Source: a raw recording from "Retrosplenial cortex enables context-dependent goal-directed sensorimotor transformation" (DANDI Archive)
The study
Thirsty head-fixed mice learn to lick for water within 1 s of a brief deflection of one whisker, but only while one of two alternating background noises plays; licking after a tone is always rewarded. The authors ask how context changes the flow of cortical activity from sensation to movement.

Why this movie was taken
It is one of many sessions, a calcium-insensitive control for the calcium-imaging mice. Awake mouse PB193 carries GFP (line inferred), so brightness reflects blood, movement or stray light, not calcium. One panel shows left dorsal cortex through the cleared skull: anterior right, lateral up, midline along the bottom (possibly rotated or mirrored). The top right corner is outside the brain. Approximate atlas positions (x from left, y from top, %): whisker S1 (36,42), auditory (26,18), tongue/jaw M1 (74,52), whisker M1/M2 (70,81), retrosplenial (43,90). Pink noise (whisker rewarded). Whisker deflection 2.9 s, first lick about 3.8 s, water; tone 17.0 s, first lick about 18.1 s, water; other movements are not listed. The clip runs 0 to 29.85 s, 200 frames, each averaging 15 raw frames (0.15 s). Grey is dF/F minus each pixel's 25th percentile, -2.3% (black) to +4.2% (white), smoothed, without haemodynamic correction; single cells are not resolved. Pixels 27.8 µm; enlarged 2x.

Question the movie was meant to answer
What brightness changes, if any, appear without a calcium indicator, where, and when relative to stimuli and licking?

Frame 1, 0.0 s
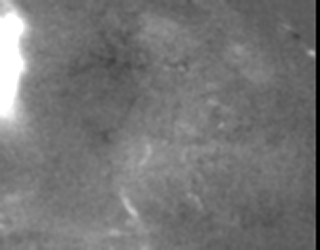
The dorsal cortex of an awake, thirsty mouse is under view through cleared skull, with sensory areas toward the back, motor areas toward the front and retrosplenial cortex near the midline. GFP in this animal does not report calcium, so neurons can fire without changing its brightness directly. Blood can: haemoglobin absorbs both excitation and emitted light, so a dilating arteriole or a rise in local blood volume should dim the tissue, and constriction or drainage should brighten it. In other work, these vascular responses follow local activity and arousal over roughly one to several seconds. A whisker deflection, a tone and rewarded licking will now test how much such signals, plus movement, could pass for neural activity.

Before any stimulus, most of the cortex sits close to its baseline, with no area clearly standing out. A faint, branching darker zone lies between auditory cortex and whisker S1, probably where vessels hold slightly more blood. Thin bright streaks near retrosplenial cortex and farther forward look like vessel segments that are narrower or slightly displaced. The saturated patch at the posterolateral edge, beyond auditory cortex, is too bright and sharply bounded for an ordinary blood response; stray light or movement at the preparation's edge is likelier.

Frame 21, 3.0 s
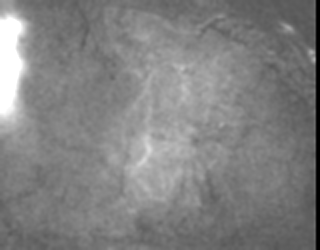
Before the whisker moves, slow, spontaneous changes in blood already modulate this cortex. Tissue brightens broadly by about 1%, peaking near 0.8 s, and the dark branching zone between auditory cortex and whisker S1 fades. The whole cortex then dims until 2.1 s and recovers about half of that by 3.0 s. With no listed stimulus in that period, blood volume drifting with arousal or vasomotion is a likely cause.

A branching vessel just anterior and medial to whisker S1 is bright by 0.6 s and gains little afterwards. Because zero is each pixel's 25th percentile, a resting vessel can sit above it, so this need not mean narrowing. Branches nearer the midline darken from about 1.1 s, probably as they fill. The streak near retrosplenial cortex has faded.

At 3.0 s, just after the deflection, paired bright and dark edges appear along the anterolateral margin, where they were absent at 2.8 s. This looks like a small brain or head shift, perhaps evoked by the whisker stimulus, because vessel dilation would rarely be so fast. Whisker S1 shows no distinct focal response.

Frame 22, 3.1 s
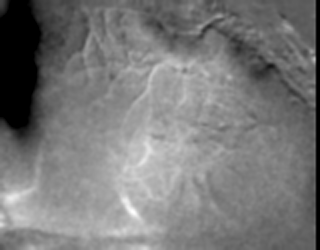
The mouse now appears to move: within about 0.3 s of the whisker deflection, and well before the first lick at 3.8 s, the brain shifts or tilts beneath the skull. Large changes arrive together in a single 0.15 s step. The saturated posterolateral patch turns fully dark, the anterolateral margin gains a broad dark border, and a bright band appears along the posterior midline. Arterioles cannot change calibre this quickly, so displacement is the likeliest reason why fine branches lateral to auditory cortex and whisker S1 suddenly stand out. The veins draining toward the midline, including the streak near retrosplenial cortex, brighten in the same step. They too may simply be displaced, but they could also be losing blood: in other mice, large midline draining veins lose haemoglobin early after locomotion begins, before the cortex fills (PMC11931294).

A deflection-evoked startle, whisking or postural adjustment is a plausible trigger; the patch's reversal may reflect nearby ear or skin moving. The brightening is confined to cortex near the midline. Whisker S1 and auditory cortex change by only about 0.1%, so neither shows a focal response. With a calcium indicator, the midline brightening could be mistaken for rapid retrosplenial activation.

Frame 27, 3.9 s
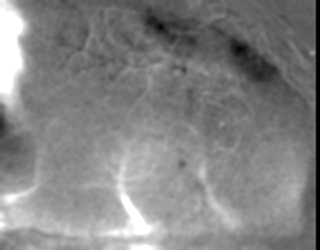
Blood is probably leaving the large veins that drain toward the midline, and arterioles in tongue/jaw S1 begin to dilate before the mouse licks. By 3.3 s, the vessel near retrosplenial cortex brightens along its length with its side branches, and a second brightens beside whisker M1/M2; both stay bright through 3.9 s. Neither has the paired bright and dark edges of a sideways shift, so emptying is likelier than displacement, though tilt or focus change remains possible. In other work, body movement changes intracranial pressure and moves the brain, and large draining veins lose haemoglobin before the arterial rise (PMC11931294).

From about 3.5 s, tongue/jaw S1 dims steadily, partly along thin vessel lines, losing about 1.3% by 3.9 s. This begins about 0.6 s after the deflection and 0.3 s before the first lick, so neither licking nor water can have started it; arousal, whisker input or the earlier movement could.

The posterolateral patch flips from dark to saturated between 3.5 and 3.8 s, so something near the ear or skin is also moving before the first lick. Whisker S1 shows no distinct focal response, but the vein beside whisker M1/M2 could mimic premotor activity and the dimming could mimic early orofacial suppression.

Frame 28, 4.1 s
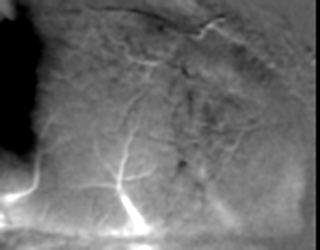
The mouse has just begun licking, and its movement again changes the preparation's edge faster than blood could. Within 0.15 s the posterolateral patch flips from saturated to fully dark and reaches further toward auditory cortex, so an ear, skin fold or its shadow probably moved there. The anterolateral dark patches fade while sharp dark and bright lines appear along the lateral margin, consistent with another small brain shift.

The vein near retrosplenial cortex stays bright through this jolt, and its side branches stand out further laterally. That persistence supports sustained narrowing or emptying, although a held tilt could also preserve it. The vein beside whisker M1/M2 dims, so it is perhaps refilling or shifting.

The dimming of tongue/jaw S1 continues through the jolt at the rate it had before licking, about 0.5% per 0.15 s, and thin dark branches sharpen there. A steady course across a sudden shift favours early arteriole dilation, 1.2 s after the deflection, although displacement probably adds to the sharpness of some lines. Neither tongue/jaw cortex nor whisker S1 shows a distinct focal brightening.

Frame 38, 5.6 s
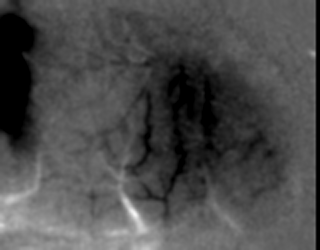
Arterioles supplying orofacial sensorimotor cortex are now dilating strongly, which is probably functional hyperaemia. The thin dark branches over tongue/jaw S1 keep darkening, and the long branch bordering whisker S1 anteriorly darkens in step with them and stands out by 4.5 s, as do the medial branches. Tongue/jaw S1 has dimmed by nearly 4% from its level before licking by 5.1 s. Diffuse dimming also spreads between the vessels, taking tongue/jaw M1 below zero by 4.2 s and lower still by 5.6 s, consistent with blood volume rising in smaller vessels too.

The sharp anterolateral lines fade by 4.8 s while the branches keep darkening, so dilation now explains them better than displacement. Whisker input, orofacial movement and arousal could all drive this response; its centre in tongue/jaw S1 rather than whisker S1 favours an orofacial or general movement contribution, although the dimming was under way before the first lick.

The retrosplenial vein stays bright while its side branches fade, perhaps refilling. The posterolateral patch breaks up and re-darkens, showing continued movement there. With a calcium indicator, this dimming could mask activity or mimic suppression in orofacial cortex.

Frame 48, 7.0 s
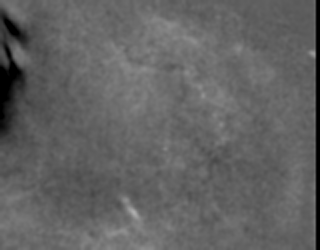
The arterioles have passed their peak dilation and are narrowing back, ending this hyperaemic response. The vessels and intervening tissue between whisker S1 and tongue/jaw M1 are darkest around 5.8 s, about 2.9 s after the deflection and 2 s after the first lick. By 6.0 s, weaker dimming reaches whisker S1 and posteromedial cortex, so the blood response becomes regional. Recovery is fastest from 6.0 to 6.6 s; only short lateral arteriole segments remain distinct at 6.8 s, while faint dimming lingers posteromedially.

The veins near the posterior midline and whisker M1/M2 lose their brightness over the same period, and the retrosplenial vein shortens and fades. They are probably refilling as arterial expansion or movement-related pressure eases. The posterolateral patch shrinks into stripes by 6.3 s and then holds steady, suggesting quieter movement or a new posture.

With a calcium indicator, this rapid rebrightening could pass for renewed motor activity after licking.

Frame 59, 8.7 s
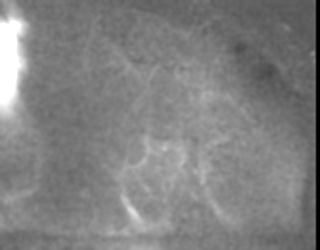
The mouse probably moves again on its own: no stimulus or lick is listed near 8.4 s, yet the events that surrounded the whisker trial partly recur. The posterolateral patch holds steady until 8.1 s, brightens by 8.4 s and saturates by 8.7 s. Fine paired edges outline vessels across the cortex at 8.4 s, showing a brain shift smaller than the earlier one, then mostly fade as the tissue brightens broadly and the anterolateral margin darkens.

The veins near retrosplenial cortex and whisker M1/M2, faint until 8.1 s, are bright along their length by 8.7 s. This recurrence ties their brightening to movement rather than to whisker input or reward; pressure squeezing blood out remains likely, though tilt could contribute.

Before the shift, posterior cortex dims slightly. Branches anteromedial to whisker S1 brighten gradually from 7.7 s, but they do not exceed their brightness before the whisker trial, so these arterioles are probably still narrowing back to rest after the hyperaemia. With a calcium indicator, the broad brightening could pass for spontaneous cortical activation.

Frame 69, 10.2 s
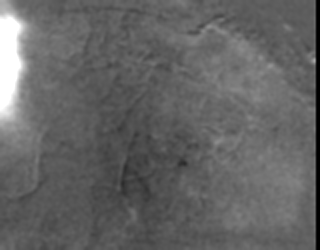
Blood is probably returning to a cortex that movement had just squeezed. Through 9.3 s the retrosplenial vein stays bright and a branching network brightens from near whisker S1 down to it, but by 9.4 s most of that network has faded, fast enough to suggest pressure release or tilt. Some of these branches may be arterioles at rest and others veins draining toward the midline; brightness alone does not separate them here.

A slower dimming starts at 9.4 s, is clear by 9.8 s and deepens to 10.0 s between whisker S1 and retrosplenial cortex, while anterior cortex stays brighter. It starts about 1 s after the 8.4 s shift, so a movement-related rise in blood volume is possible even without a listed stimulus, but no arteriole darkens along its length and spontaneous swings of similar size occur without movement. Its more medial centre differs from the whisker-trial response in tongue/jaw S1 and may reflect body or limb movement.

At 10.2 s, paired edges along vessels and the anterolateral margin signal another brain shift, so the sharper dark vessel lines are not simply dilation. The posterolateral patch stays saturated.

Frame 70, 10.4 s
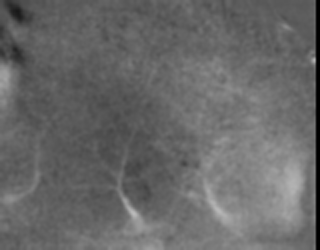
The mouse is still moving, and the veins draining toward the midline apparently lose blood again. Within one 0.15 s step, the retrosplenial vein changes from paired bright and dark edges to brightness along its length, strongest toward the midline, with thin side branches. The posterior midline vein and the one beside whisker M1/M2 brighten with it. This is the third such episode and the second with no listed stimulus, which strengthens the link to movement; a pressure pulse could squeeze all three veins together, but such speed also leaves room for tilt or a focus change.

The dark vessel lines and anterolateral edges of 10.2 s vanish, confirming a brief brain shift there. The diffuse dimming between whisker S1 and retrosplenial cortex survives the jolt, which supports raised blood volume. The posterolateral patch collapses to grey with dark streaks, probably as ear or skin moves.

Medial frontal cortex brightens around and in front of whisker M1/M2, which a calcium indicator could make look like premotor activity.

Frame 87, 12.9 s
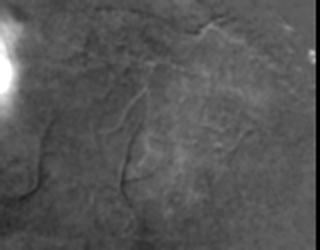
The cortex recovers from the dimming that followed movement, and the veins that drain toward the midline are probably refilling. The veins by the posterior midline and whisker M1/M2 lose their brightness by 10.8 s, and the last bright retrosplenial segment shrinks away by 11.7 s, as if the squeeze had lifted. The dimming between whisker S1 and retrosplenial cortex is deepest at 10.5 s, then clears as the cortex brightens to 11.4 s, suggesting that blood volume falls again.

Posteromedial cortex dims once more from 11.9 s, and the retrosplenial vein turns faintly dark at the same time; both deepen until 12.9 s, when the posterior midline vein is also dark. A faint paired edge at the anterolateral margin accompanies this from 11.9 s and sharpens at 12.9 s. Fuller veins and a slowly held displacement therefore cannot be separated. Branches anteromedial to whisker S1 become bright again over the same period, without exceeding their brightness before the whisker trial. The vein beside whisker M1/M2 shows no clear reversal, arguing against uniform refilling.

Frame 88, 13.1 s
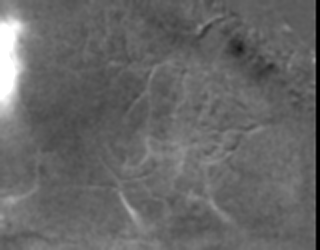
The mouse is probably moving again, and blood or the brain itself shifts too fast for ordinary vascular regulation. Within 0.15 s, the posterior midline vein and the medial part of the retrosplenial vein flip from dark to bright, and the vein beside whisker M1/M2 brightens with them. This is the fourth such episode, again with no listed stimulus. As at 10.2 to 10.4 s, dark or paired vessel edges come first and bright veins follow, as if one movement displaces the brain and then squeezes or tilts it.

The veins had darkened over about a second, so some refilling remains possible, but their sharpest dark outlines at 12.9 s appeared and vanished in single steps and were mostly displacement. New paired edges near tongue/jaw M1 and dark spots along the anterolateral margin confirm motion, so venous emptying is only part of the explanation. Diffuse dimming persists between auditory and retrosplenial cortex, more like raised blood volume. Movement-related hyperaemia, if it recurs, should deepen the dimming more than a second from now.

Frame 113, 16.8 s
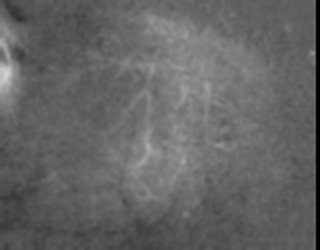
The mouse apparently settles, and arterioles in front of whisker S1 probably come back to their resting calibre as blood volume drifts. The bright midline-draining veins of 13.1 s and the anterolateral edges are gone by 13.5 s, and the posterolateral patch has collapsed from saturated to grey with dark streaks. The cortex then brightens broadly to 14.3 s. That is when I expected hyperaemia to dim it, so that prediction fails: the dimming present at 13.1 s clears instead. Posterior and midline cortex do dim by 15.6 s, but this is too late and diffuse to credit confidently to the earlier movement.

The branching vessel anteromedial to whisker S1 stays bright throughout, and its finer lateral branches emerge from 15.0 to 16.2 s. They reach the brightness they had in the quiet seconds before the whisker trial and no more, so they show recovery, not constriction past rest. They strengthen without the draining veins, which suggests that they are arterioles.

The posterolateral patch rebrightens by 16.2 s, perhaps from a small ear movement. Auditory cortex already looks slightly dim at 16.8 s, before the tone, so dimming there cannot automatically be called a sound response.

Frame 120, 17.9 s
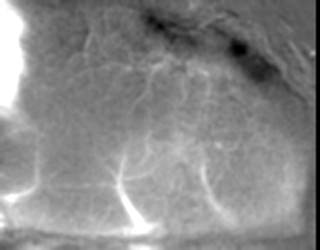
The mouse moves soon after the tone, and blood is probably being squeezed from the midline-draining veins before the first lick at 18.1 s. Only slight darkening along the anterolateral margin is visible at 17.1 s; by 17.25 s, a quarter of a second after the tone, that margin is black, fine edges outline the lateral vessels and the posterolateral patch has brightened sharply, so the brain has shifted. The shift then holds while the lateral outlines soften.

The veins follow a different course: the posterior midline, retrosplenial and whisker M1/M2 veins are faint at 17.4 s and brighten progressively to 17.9 s, with side branches emerging. In this fifth episode, their gradual rise after the abrupt shift favours emptying over tilt, though slow tilt cannot be excluded; an early loss of haemoglobin from large draining veins also opens the response to locomotion in other mice (PMC11931294).

The cortex as a whole brightens only with the veins, after 17.4 s, and auditory cortex loses its slight dimness with its surroundings, showing no focal sound response. Medial frontal and posterior midline tissue brightens most, and with a calcium indicator this could mimic tone-driven preparation to lick.

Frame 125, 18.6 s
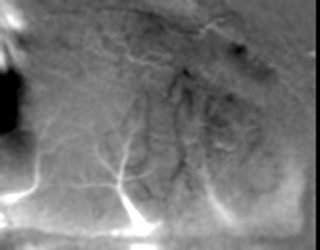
Arterioles supplying sensorimotor cortex are again dilating, this time after a tone. Dark branches between whisker S1 and tongue/jaw M1 are barely visible at 18.1 s, clear by 18.3 s and deeper by 18.6 s, largely where bright branches ran at 17.9 s. Paired edges at 18.5 s reveal a brief brain shift, but the branches darken before it and remain afterward, favouring dilation.

This repeats the whisker-trial response without a whisker deflection, so whisker input is not required. The darkening starts around the first lick, about 0.7 to 0.9 s after the first brain shift, so it probably follows arousal or earlier movement rather than licking or water.

The retrosplenial vein dips in brightness at 18.1 s, then brightens again with longer side branches, while the lateral part of the whisker M1/M2 vein fades. Such uneven changes suggest pressure and tilt both contribute. The posterolateral patch turns partly dark by 18.3 s, probably from facial or ear movement accompanying licking. Auditory cortex shows no focal response.

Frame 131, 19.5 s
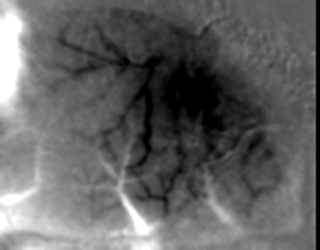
Arterioles across sensorimotor cortex keep dilating, and the hyperaemia now recruits a much larger arterial tree. The branches over tongue/jaw S1 and the long branch anterior to whisker S1, both already dark at 18.6 s, deepen together; the lateral branches reaching over auditory cortex follow, clear from about 18.9 s, then frontal branches near whisker M1/M2 by 19.2 s. Dimming then spreads between the vessels over tongue/jaw S1, reaching the bottom of the measured range by 19.5 s, as smaller vessels probably fill. In other work, dilation runs back from arterioles to the pial arteries upstream in awake mice (PMC7481125), which may help explain this spread.

The retrosplenial vein stays bright beside darkening branches, so arteries and veins now separate clearly. Auditory cortex darkens mainly along vessels, about 2 s after the tone, so this is not a focal sound response.

The posterolateral patch flips from dark to saturated by 19.5 s while paired frontal vessel edges appear: movement continues, probably with licking, but cannot explain the steady darkening. With a calcium indicator, this could mask sensorimotor activity during reward.

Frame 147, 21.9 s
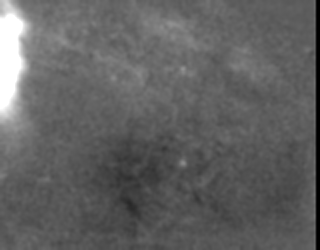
The hyperaemic response peaks and then reverses, with arterioles probably narrowing back from the lateral side toward the midline. Dimming over tongue/jaw S1 lies at the bottom of the measured range from 19.5 to 20.2 s, so its exact peak is hidden, and the cortex around it is darkest at about 20.2 s. That is roughly 2.5 to 3.3 s after the tone and 1.4 to 2.2 s after the first lick, overlapping the timing of the whisker trial. A shared arousal or movement drive therefore remains likely. Branches over auditory cortex fade from 20.3 s, while the medial end of the long branch and its neighbours are still broadening and stay darkest at 20.7 to 21.1 s. By 21.9 s only diffuse dimming remains lateral to the retrosplenial vein, perhaps blood lingering in small vessels.

The midline-draining veins fade steadily, and by 21.9 s the retrosplenial vein and a short segment beside whisker M1/M2 are dark. With no paired edges or jolt, refilling past baseline is more credible here than at 12.9 s. The posterolateral patch stays saturated, so its brightness does not track venous emptying.

With a calcium indicator, this medially travelling recovery could mimic spreading activity.

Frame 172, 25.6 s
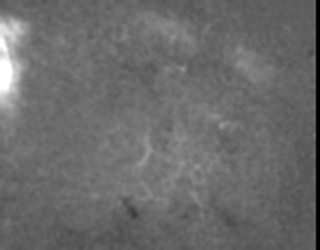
Arterioles in front of and medial to whisker S1 probably return to about their resting calibre after the tone-trial hyperaemia. Their branches emerge bright by 22.8 s, where diffuse dimming lay at 21.9 s, and peak at 23.4 to 23.7 s, with one curved segment still distinct at 25.6 s. That segment only regains its brightness from before the whisker trial. The medial branches briefly exceed it, by about 0.1%, so any constriction past rest is slight and short.

The retrosplenial vein stays dark, clearly more so than before either trial, and nearly disappears at 23.9 to 24.4 s before returning. Venous volume outlasting arterial dilation would fit.

A broader swing runs on top: the cortex dims at 22.6 s, brightens nearly everywhere by 23.7 s, then drops by 24.6 s. Vasomotion or arousal may drive it, but a small movement falls within it: at 23.9 s a paired edge forms at the anterolateral margin, the midline-draining veins lighten briefly, and the posterolateral patch then collapses. The branches outlast it, so they are not simply part of it. With a calcium indicator, this return of brightness could pass for late post-reward activity.

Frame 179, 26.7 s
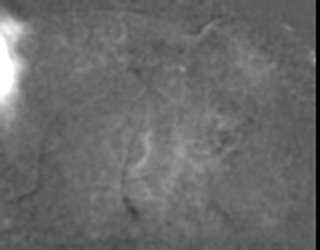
The mouse probably starts another movement at the end of an otherwise quiet second, again with no listed stimulus or lick. Until 26.6 s the curved branch anteromedial to whisker S1 stays bright and the tissue in front of it brightens slightly. Its brightness matches that before the whisker trial, so the arteriole there is probably at rest while slow vasomotion shifts the tissue around it.

Then, within 0.15 s, thin dark lines appear along posterior vessels and lateral to the retrosplenial vein, a paired edge forms at the anterolateral margin and the posterolateral patch expands. Such speed and spread indicate a small brain shift, which probably also makes the curved branch look wider.

The retrosplenial vein remains dark, as it was before the shift, consistent with lingering venous blood. If this repeats earlier episodes, the midline-draining veins should brighten next; their staying dark would suggest a displacement too weak to squeeze blood out.

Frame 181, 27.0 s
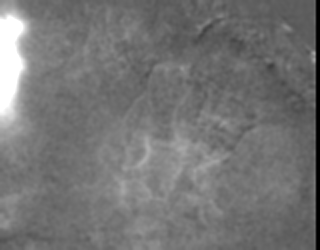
The mouse is moving, though the brain shifts less than in either licking trial, and the midline-draining veins brighten as I predicted, but too briefly for a sustained squeeze. By 26.9 s, the posterior midline and retrosplenial veins have turned from dark to bright along much of their length, and the vein beside whisker M1/M2 brightens with them. By 27.0 s, most of that brightness is gone, leaving only a diffuse bright spot near the retrosplenial vein's medial end. This could be a short pressure pulse, but such a fast reversal gives more weight to tilt or displacement than the tone trial did.

Several signs support back-and-forth motion: the posterolateral patch goes largely dark and then saturates again, the anterolateral margin's paired edge reverses polarity, and a new dark and bright edge appears medial to tongue/jaw M1. The curved branch anteromedial to whisker S1 survives both jolts unchanged, so its brightness is a stable vascular feature and not a product of displacement. If movement drives hyperaemia again, the branches there should darken from about 28 s.

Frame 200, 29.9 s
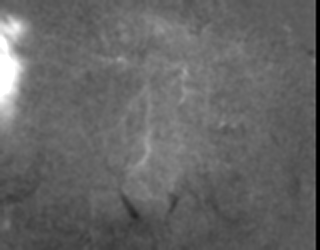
Arterioles in front of whisker S1 stay near their resting calibre, so the movement-driven hyperaemia I predicted from about 28 s does not appear. The curved branch remains bright throughout, at the level it had before the whisker trial, and by 29.9 s it continues laterally, with another bright branch in front of it. Diffuse dimming at 28.9 to 29.4 s, strongest posteriorly, spares these branches; falling arousal or slow vasomotion may drive it.

The shift edges have gone by 27.4 s, but the cortex brightens broadly again and stays bright to 28.4 s. At 27.75 s the retrosplenial, posterior midline and whisker M1/M2 veins brighten together for about 0.3 s, a second short pulse with no clear jolt, which suggests pressure more than displacement. The retrosplenial vein then darkens from 28.5 s, joined by a short segment ahead of it by 29.4 s, consistent with venous refilling.

Because hyperaemia was strong in both rewarded trials but absent here and at 14.3 s, brief movement alone is probably insufficient; larger movement, arousal or sustained licking likely contributes. Without calcium sensing, movement and blood still produce fast brightening and delayed dimming.

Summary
GFP brightness here reports blood absorption, movement and stray light. Within 0.3 s of the whisker deflection (3.1 s) and of the tone (17.25 s), the mouse moves and the brain shifts under the skull. Midline-draining veins then brighten, probably because pressure squeezes blood out, though tilt may contribute; in other mice such veins lose haemoglobin early after locomotion begins (PMC11931294). Weaker episodes follow without listed stimuli near 8.7, 10.4, 13.1, 23.9, 26.9 and 27.75 s.

Arterioles centred on tongue/jaw S1 dilate more slowly. Dimming starts there at about 3.5 s, 0.3 s before the first lick, and at about 18.0 to 18.1 s, close to the first lick. It is deepest near 5.8 s, and lies at the bottom of the measured range from 19.5 to 20.2 s. The tone response recruits more lateral arterial branches and recovers toward the midline, but a whisker trial from another session of this mouse recruits the same branches, so this is not specific to the tone. A weaker dimming, without arteriolar lines, follows movement from 9.4 s.

Afterwards the arteriolar branches return to about their brightness before the whisker trial, while the retrosplenial vein stays darker than before from 21.9 s to 26.7 s. Slow vasomotion or arousal swings of about 1% continue throughout.

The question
This movie answers it clearly for the kinds of change and their timing, but only partly for their causes. Without calcium sensing, these signals appear:
- Edge artefacts at 3.1 and 17.25 s, before licking.
- Bright midline-draining veins and midline cortex (3.1 to 3.9 s, 17.5 to 17.9 s). Only after the tone does brightening also reach lateral cortex.
- Dimming centred on tongue/jaw S1, reaching tongue/jaw M1, visible at 5.6 and 19.5 s and followed by rebrightening.
- Slow, broad swings unrelated to listed events.

Neither whisker S1 nor auditory cortex shows a distinct focal response, so stimulus-locked focal sensory signals are not mimicked here. Premotor-like midline brightening and orofacial suppression could be. Mice with a calcium-insensitive red protein in a related task likewise showed positive midline and frontal signals but no clear whisker-evoked response (PMC8285666). Two rewarded trials in one mouse, with incomplete movement records, cannot separate stimulus, arousal, licking and reward.

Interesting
1. Veins brighten first and stay bright while arterioles darken (5.6, 19.5 s). Movement may squeeze venous blood out as hyperaemia begins. I am moderately sure: another session of this mouse and two other GFP mice show the same order, but tilt or changing oxygenation could also brighten veins. Two-photon venous diameters with intracranial pressure and body video would test this.

2. Strong arteriolar dilation follows both rewarded trials, in overlapping branches, but not the movements near 13.1 and 27.0 s. Arousal, sustained licking or reward may be needed. My confidence is low to moderate, since brain shifts were also smaller in those movements and the clip ends soon after 27 s. Unrewarded trials and free water, with pupil and jaw tracking, would separate these.

3. In the whisker trial, tongue/jaw S1 dims before the first lick, so licking did not start it. Orofacial suppression by neurons is known in a related task, at about 0.2 s (PMC8285666), earlier than the 0.6 s seen here. I am fairly sure of the order in this trial, but in this mouse's other session the dimming began only after the first lick. Aligning many GFP trials to jaw or face movement would decide what drives it.

